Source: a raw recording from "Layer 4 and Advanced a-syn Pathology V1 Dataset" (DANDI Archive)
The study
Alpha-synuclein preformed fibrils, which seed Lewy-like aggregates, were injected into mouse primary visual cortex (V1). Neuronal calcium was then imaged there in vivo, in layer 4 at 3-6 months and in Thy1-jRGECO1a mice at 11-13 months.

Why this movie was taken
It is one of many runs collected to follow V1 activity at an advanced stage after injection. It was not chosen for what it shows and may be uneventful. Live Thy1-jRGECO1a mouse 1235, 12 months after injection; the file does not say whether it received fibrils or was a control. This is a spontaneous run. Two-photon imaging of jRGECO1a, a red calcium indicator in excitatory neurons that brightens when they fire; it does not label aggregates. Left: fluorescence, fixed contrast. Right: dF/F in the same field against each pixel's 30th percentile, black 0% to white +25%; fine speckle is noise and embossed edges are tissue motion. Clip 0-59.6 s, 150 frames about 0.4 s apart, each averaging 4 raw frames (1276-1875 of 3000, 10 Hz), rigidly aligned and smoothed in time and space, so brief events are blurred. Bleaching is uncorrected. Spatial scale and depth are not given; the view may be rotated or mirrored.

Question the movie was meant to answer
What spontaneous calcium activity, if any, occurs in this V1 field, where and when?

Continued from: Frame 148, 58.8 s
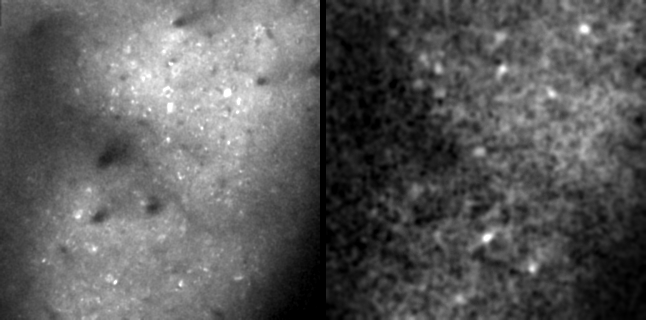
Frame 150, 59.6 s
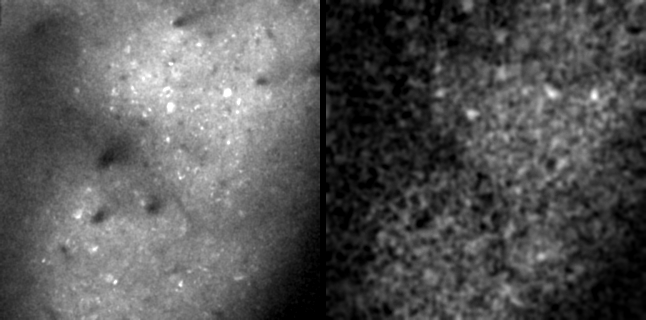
The cortical network's last swell peaks at 59.2 s, at about 11% on the flank and in the dense patch, and begins to wane by 59.6 s. Decline is clearest in the dense patch, to about 8%, while the tissue past the vessel gaps barely changes near 8%. Fading input to the dense side would explain this. The final frame is noisier because it has no later frame to be smoothed with, so changes in the shape of puncta there are not good evidence of a focus shift.

The elongated structure past the gaps weakens by 59.2 s and is gone by 59.6 s, supporting a brief calcium transient in a dendrite. A flank spot lights at 59.2 s beside only a faint punctum and persists, probably new spiking. Another remains strong over a large fixed punctum, and one appearing at the patch's band-side border also overlies bright material, so neither is secure evidence of firing.

Across the clip, brief transients in scattered compact structures, several with the round or ring shape of cell bodies, are the best evidence of spontaneous activity. They crowd into 39.6–45.6 s, and a number of sites fire more than once. Shared neuropil swells recur irregularly. Because the fixed puncta do not follow them, they are probably real activity, but their cause and any separate inputs remain uncertain.

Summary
Excitatory V1 neurons admit calcium when they spike. jRGECO1a brightens, then dims as pumps and exchangers clear the calcium. Here, most of the signal comes from neuropil. Several compact structures are round or ring-shaped with a dark centre, as expected of cell bodies whose nuclei exclude the sensor (PMC6181368); others may be dendrites.

With no imposed stimulus, neuropil swelled irregularly, near 1.6–2.0, 6.4, 8.8, 15.6, 18.8, 28.0, 30.4, 32.0, 40.0, 42.0, 44.4, 48.0, 50.8–51.2 and 59.2 s, by roughly 5–15%. Between swells it fell close to silence, as at 13.2, 47.2 and 49.2 s, with the longest lull at 33.6–39.2 s. Common synaptic input probably drives the swells. The fixed puncta did not brighten and dim in proportion, as they would if overall brightness changed.

Compact structures followed their own schedules, and about 40% of the clear transients (26 of 63) fell within 40–45.6 s. Several sites repeated: the cell beside a small dark gap (8.0, 10.8–12.0, 14.4–16.4, 40.0 and 43.2–43.6 s), the band-side border cell (39.2–40.4 and 42.0–43.6 s, weakly earlier), the dense-patch structure (6.0 and 18.4 s) and a blurred one past a gap (4.4–4.8, 32.0 and 52.8–53.2 s).

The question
The movie answers largely. Spontaneous activity very probably occurs: brief transients in scattered cell bodies or dendrites of the dense patch, its flank and the tissue past the vessel gaps. The best frames are 8.0, 11.2, 18.4, 21.6, 30.4–30.8, 40.0 and 43.2 s, where strong events stand clear of the surrounding neuropil, appear in raw fluorescence and fade within about a second.

Shared swells (8.8, 28.0 and 44.4 s) are probably population activity. The shaded band and even the dark gaps joined them in proportion, so light spread from surrounding neuropil must be allowed for. Motion is a clear concern only around 39.6–45.6 s, when the tissue jittered and puncta changed slightly. Elsewhere its contribution seems small, though slight tilt cannot be excluded. One swell (14.8–16.0 s) moved raggedly from past the gaps and flank into the dense patch; no travelling wave was established. Cell identity, spike counts and any fibril effect cannot be determined.

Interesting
1. The rate of single-cell transients rose several-fold at 39.6–45.6 s, together with tissue jitter and the strongest swell. A movement or arousal episode could explain this, since V1 responses increase with locomotion (PMC3661981). The crowding is secure; the cause is a guess, and motion may add some weak spots. Recording running and pupil size would test it.

2. Some structures were active without a neuropil swell (8.0, 11.2, 21.6, 36.8 and 49.2 s), and certain sites fired repeatedly. This could mean local or intrinsically driven firing, with a few neurons dominating. Repetition is fairly secure, hyperexcitability only a guess. Longer recordings with z-stacks would identify the cells; comparing known fibril and control animals would test a link to pathology.

3. Signal seesawed between tissue on either side of the vessel gaps (3.2, 23.6 and 52.0 s), sometimes along an oblique border, while fixed puncta stayed unchanged. Partly separate inputs are a fair explanation, with low to moderate confidence. A calcium-insensitive fluorophore, with vessel-diameter recording, would separate them from tilt and blood-volume changes.

